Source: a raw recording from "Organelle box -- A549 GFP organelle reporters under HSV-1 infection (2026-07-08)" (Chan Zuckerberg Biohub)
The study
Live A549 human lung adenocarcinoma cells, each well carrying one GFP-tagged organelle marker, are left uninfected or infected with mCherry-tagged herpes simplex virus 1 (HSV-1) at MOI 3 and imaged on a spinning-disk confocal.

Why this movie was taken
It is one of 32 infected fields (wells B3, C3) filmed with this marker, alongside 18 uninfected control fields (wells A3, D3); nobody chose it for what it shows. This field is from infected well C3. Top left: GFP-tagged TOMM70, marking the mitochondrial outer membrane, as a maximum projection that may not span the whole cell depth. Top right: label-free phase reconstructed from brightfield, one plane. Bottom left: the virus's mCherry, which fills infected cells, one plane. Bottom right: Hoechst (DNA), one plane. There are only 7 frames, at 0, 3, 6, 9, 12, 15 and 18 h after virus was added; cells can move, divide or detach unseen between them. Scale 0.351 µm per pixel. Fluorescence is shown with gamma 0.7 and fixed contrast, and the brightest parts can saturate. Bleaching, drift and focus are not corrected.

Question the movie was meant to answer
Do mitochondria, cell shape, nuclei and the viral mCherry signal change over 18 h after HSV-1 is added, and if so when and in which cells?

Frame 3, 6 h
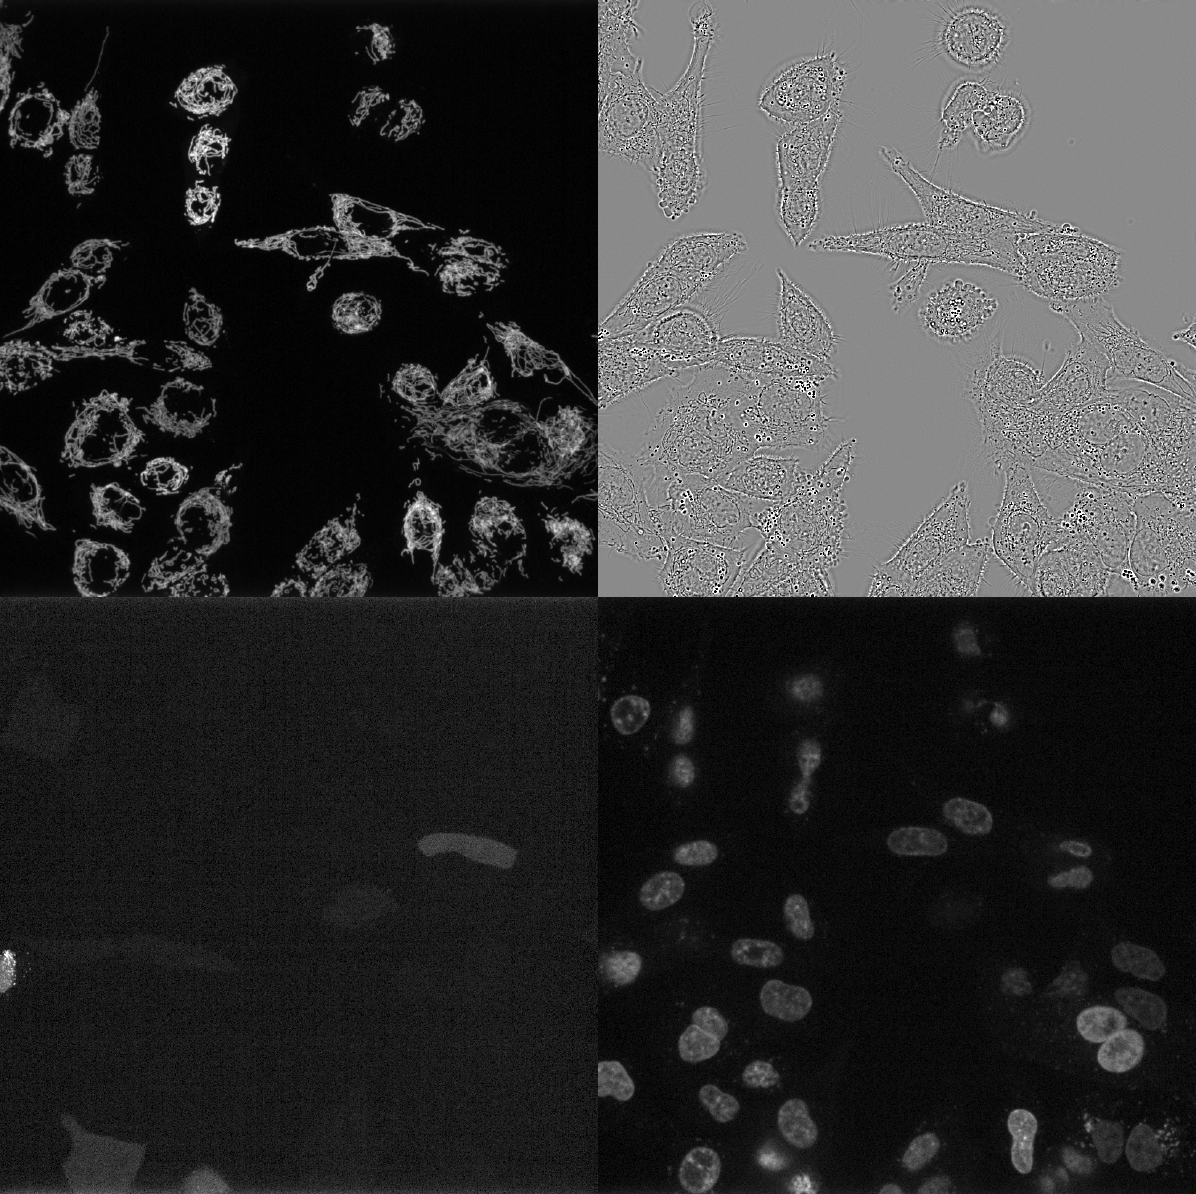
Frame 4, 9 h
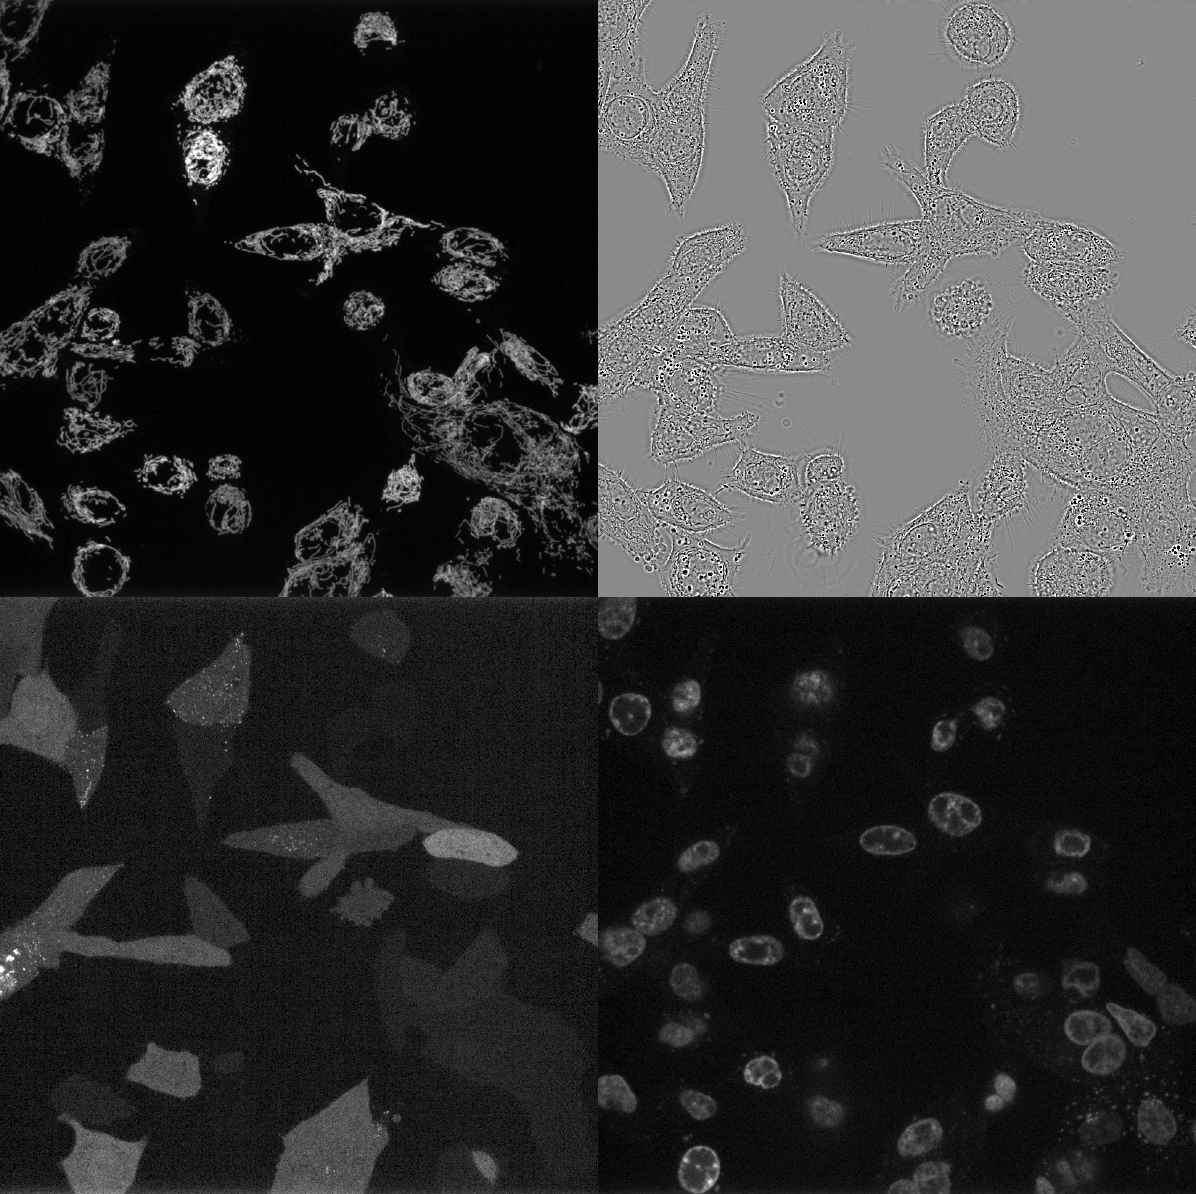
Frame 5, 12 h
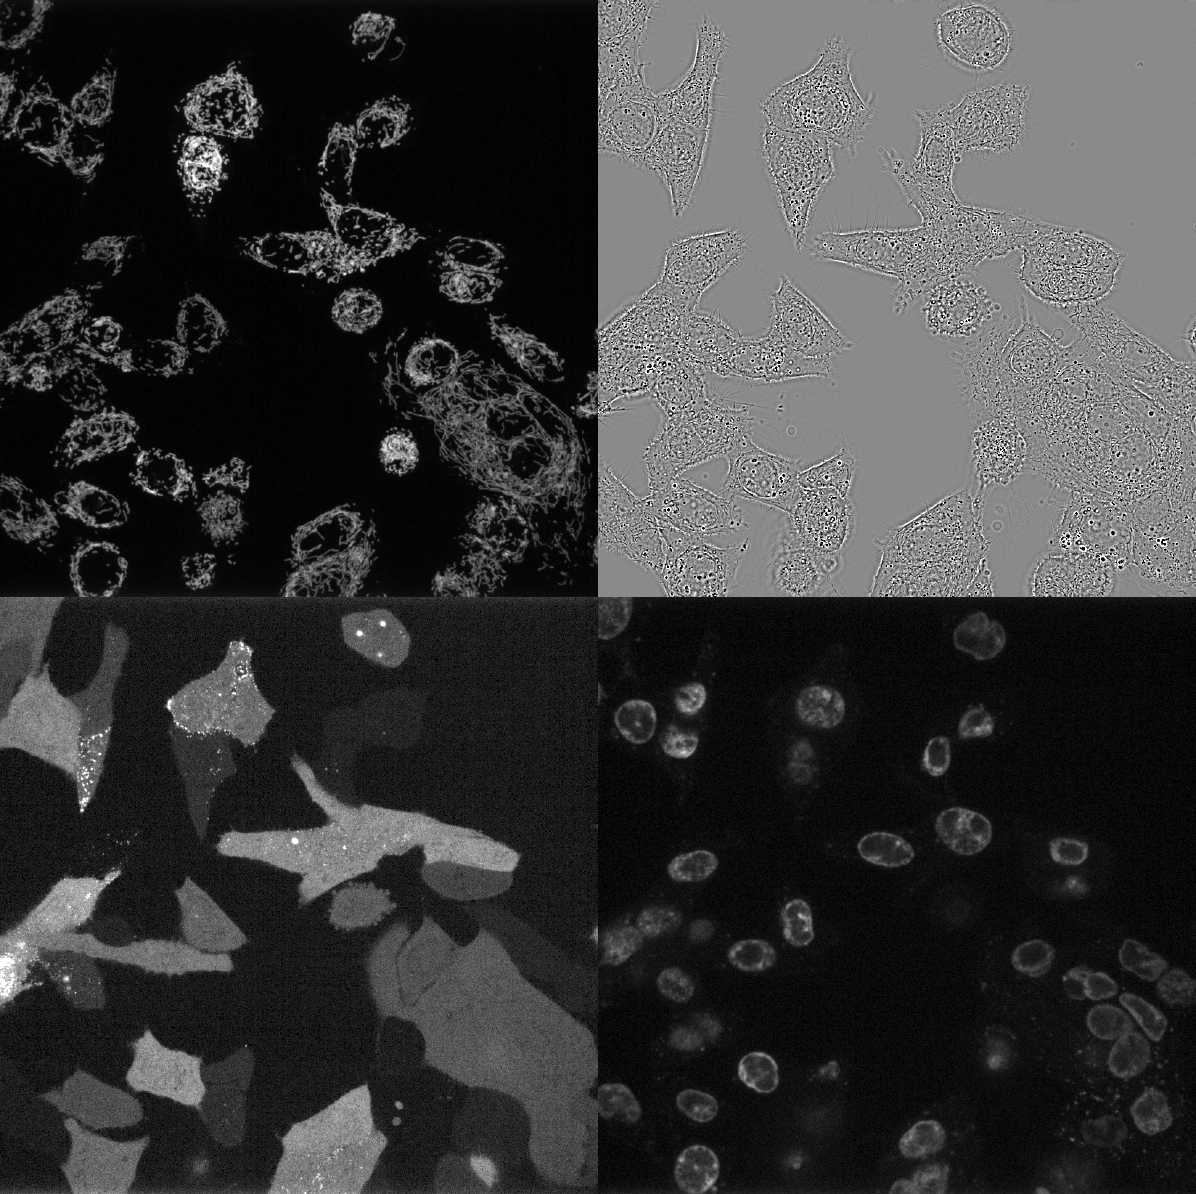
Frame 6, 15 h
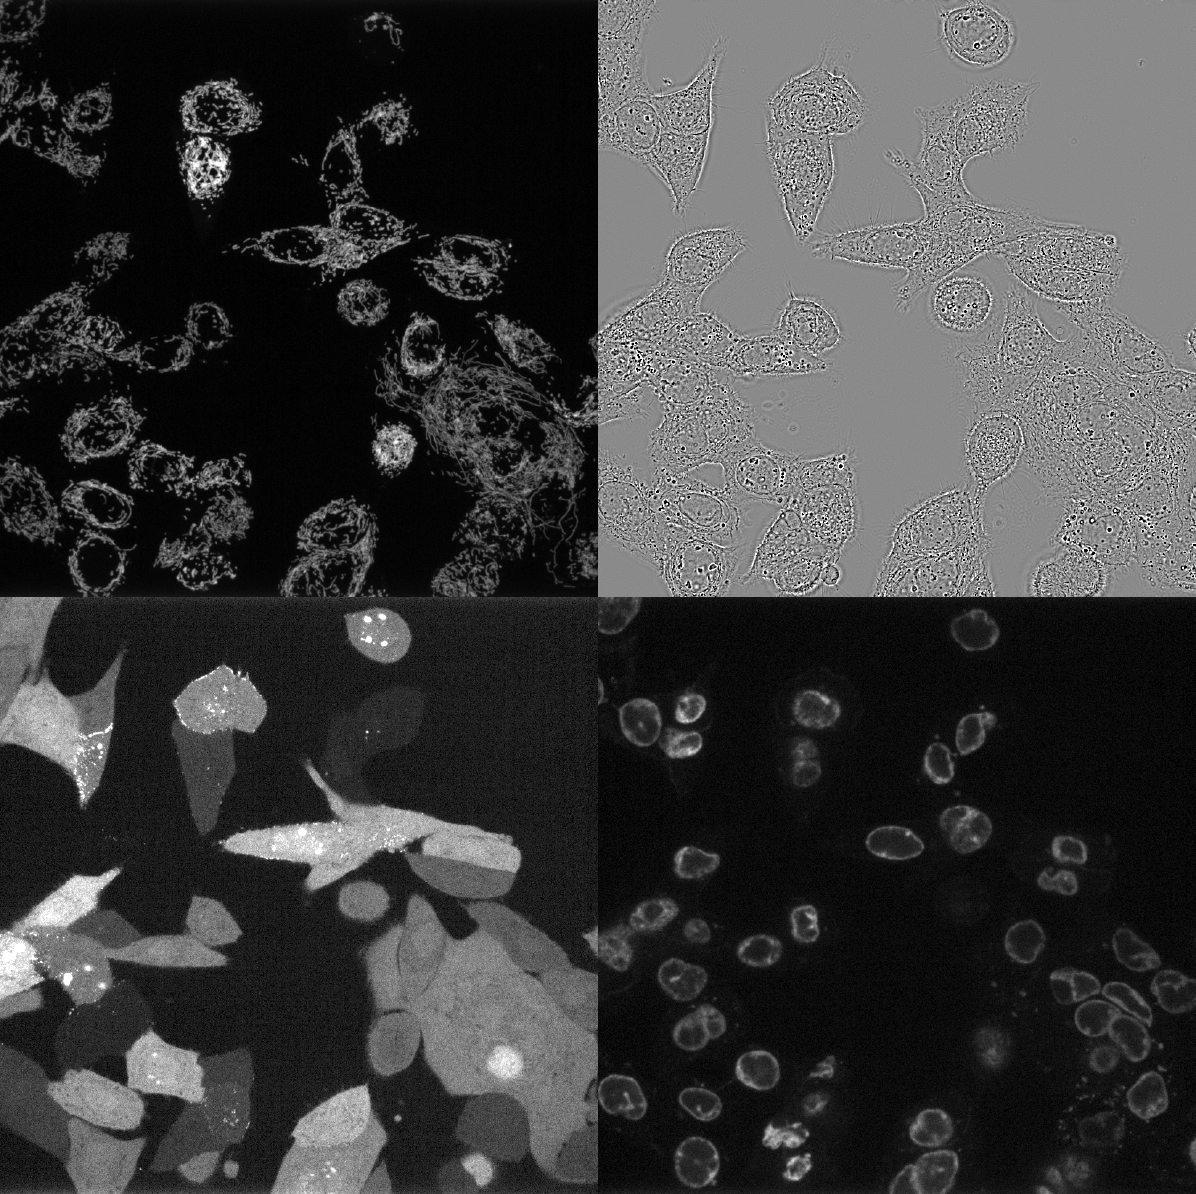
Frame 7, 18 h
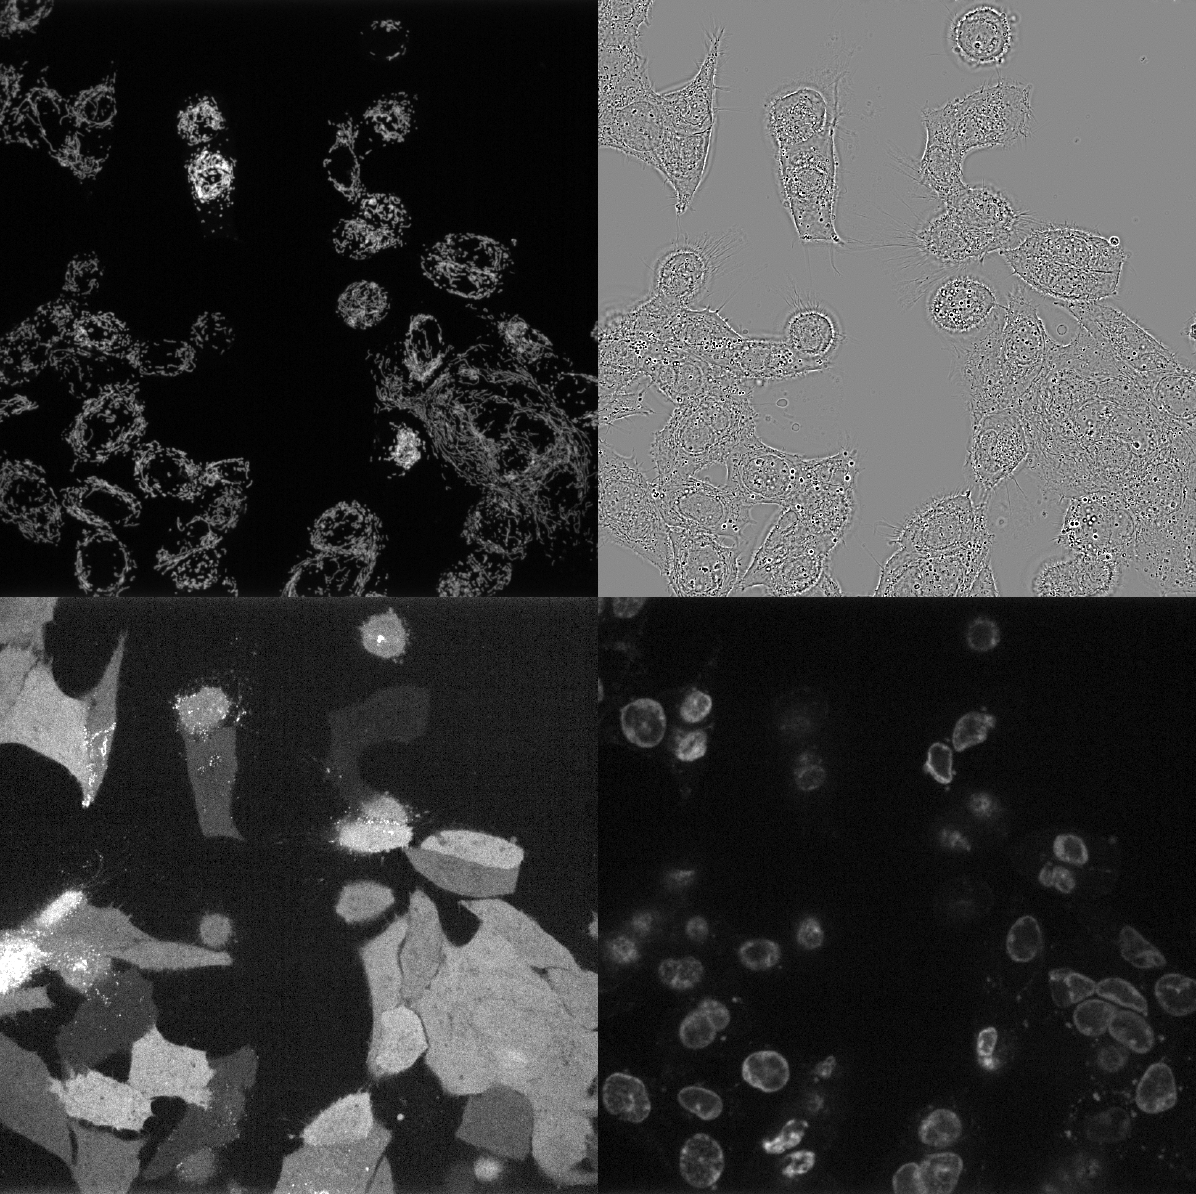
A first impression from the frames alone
Nuclei hollow early in a cell that stays an extremely low reporter expresser. Seen: at 9 h the nuclei develop rims with darker interiors while mCherry is barely above background. The cell is still one of the dimmest at 18 h, nine hours later, while its neighbours have become bright, so this does not look like a short delay. Known: expanding HSV-1 replication compartments push host chromatin to the rim. Inference: viral DNA replication may proceed with a blocked or weak late programme, the cell may carry genomes that have lost or silenced the reporter, or the rims may be a stress response.

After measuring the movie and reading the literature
Hollowed nuclei in faint-reporter cells after division
In a herpes-infected culture, a cell that divided 3 to 6 hours after virus was added gave two joined daughters whose nuclei later took on the hollow look typical of virus infection, although their viral red marker stayed among the faintest in the field; whether the division caused this is untested.

Two tests that would settle this, viral-protein or viral-genome staining and blind lineage tracking of all divisions, were not available or not run. What follows is a description with a tentative cause.

The C-shaped body above the gap comes from a cell with one large nucleus at 0 and 3 h and two small ones from 6 h: it divided after virus was added. The first reader missed this. Its viral mCherry stays very low; at 18 h its nuclei are the lowest and third lowest of 36 (46 and 60 units, median 351). That half of the observation is confirmed.

The hollowing is later and less even than described. At 9 h only the lower nucleus is hollow (0.44), within the extreme of uninfected nuclei. From 12 h it lies beyond all 246 uninfected measurements (0.24-0.29, against a minimum of 0.36); the upper nucleus does so only at 15 h (0.31) and returns to 0.49. Marginalised chromatin around growing replication compartments is well described (PMC6832731); compartments here are inferred.

A rim at low mCherry at 9 h is ordinary. Lasting dimness is the unusual part: 6% of 114 nuclei in four infected fields are below 70 units at 18 h. In focus at 15-18 h, 11 of 12 such measurements are below 0.5 against 78% of 83 bright ones (cells counted twice).

Did division cause the dimness? Four of 7 divided cells scored by eye ended in the lowest 14% of their field, but 3 ended at the 46th, 69th and 81st percentile; without the two pairs first noticed for being dim it is 2 of 5. A B3_7 cell with a hollow nucleus stayed almost dark without visibly dividing. Flattening of mCherry does not help, since bright cells flatten too. Drayman and colleagues found that 70% of cells dividing after reporter onset made no more reporter (PMC5676043), and late-cycle cells express less (PMC6570482), so the link is plausible but undecided here against a late start or few active genomes.

Could the imaging produce it? Hoechst and mCherry are single planes, not projections, and the mitochondrial projection was not used for any number. A plane effect explains the upper nucleus at 9 h, but uninfected fields imaged the same way do not give rims this deep. Gamma was inverted; the black point is unknown, so fold differences (about 5-8) are approximate. Three-hour gaps hide the division itself. The promoter of mCherry is not stated, so a weak late programme cannot be tested.

What is left as new is narrow: infection-type nuclear remodelling in a dim post-division pair, with one similar pair in C3_9.

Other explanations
1. Late start or few active genomes, unrelated to division: about 0.45, now equal to or ahead of the division reading. For: onset and level vary widely; three nuclei at 24-31 units at 9 h were already comparably hollow; 3 of 7 divided cells did not end dim. Weak evidence against: flattening at 15-18 h, but bright cells flatten too (437 from 438; 509 from 555), so it does not discriminate. Other 9 h-dim nuclei rose far more (6 to 385, 7 to 432, nearest-neighbour tracks).

2. Reporter loss or silencing, or a blocked late programme: about 0.1. Not testable: the record does not name the mCherry promoter.

3. Stress rims or normal small post-mitotic nuclei: about 0.05. Against: 0 of 42 small uninfected nuclei are this hollow. There is no separate stress control.

4. Focus, thin cell or spill-over: cannot make the lower nucleus's rim, but explains the upper nucleus at 9 h and may shade its later values. Spill-over would raise mCherry and may account for part of the B3_7 cell's small signal (+8 to +11 over empty at 18 h). A thin cell in one plane could read somewhat low.

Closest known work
Nearest: PMC5676043 (Drayman 2017, mBio; opened). Same: live single-cell HSV-1 imaging, low or stopped reporter after division in 70% of dividing cells. Different: reporter began before division, 12 h of imaging, and the passages read do not describe chromatin rims in those cells. Left as new: only that rims form in a dim post-division pair.

PMC6570482 (eLife 2019; opened): strong cell-to-cell variation; late-cycle cells express about 10-fold fewer viral genes; abortive ICP4-positive cells have diffuse ICP4 without compartments. Here dim cells have rims suggestive of compartments.

PMC6832731 (Viruses 2019; opened): marginalisation is concurrent with compartment growth. Same rim phenotype; not set against low reporter or division in the passages read.

PMC12153267 (mBio 2025; opened): 25% of HeLa cells early-positive, late-negative; genome copies rise with late reporter. Sorted cells, no lineage; rims not described in the passages read.

PMC7948757 (opened): timestamp reporter, four stages, heterogeneous. PMC10901367 (opened): dose-dependent onset.

PMC5378911, PMC5671993, PMC5138200: search text only.

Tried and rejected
Rim/core ratio alone fails on defocused nuclei, so sharp nuclei only were compared and an interior percentile added.

'Rims before mCherry are special at 9 h': rejected. Others are comparably hollow at 24-36 units. Rim follows mCherry (rho 0.63 at 9 h, 0.49 at 12 h, 0.21 at 15 h with p 0.08, 0.31 at 18 h), which goes against a general uncoupling.

'All divided cells stay dim': rejected, 3 of 7 do not.

'The plateau marks dim cells': rejected on review; bright cells plateau too. By segmentation the lower nucleus still rises slightly (48 to 60, 15-18 h) and the B3_7 cell rises slightly (7 to 14).

'Both nuclei stay hollow': rejected; the upper is back inside the uninfected range at 18 h.

Nearest-neighbour tracking lost the lower nucleus; its trace is from hand-placed points, and the upper's 63 at 15 h is 50 by segmentation. A failed script part in a check was rerun in a check.

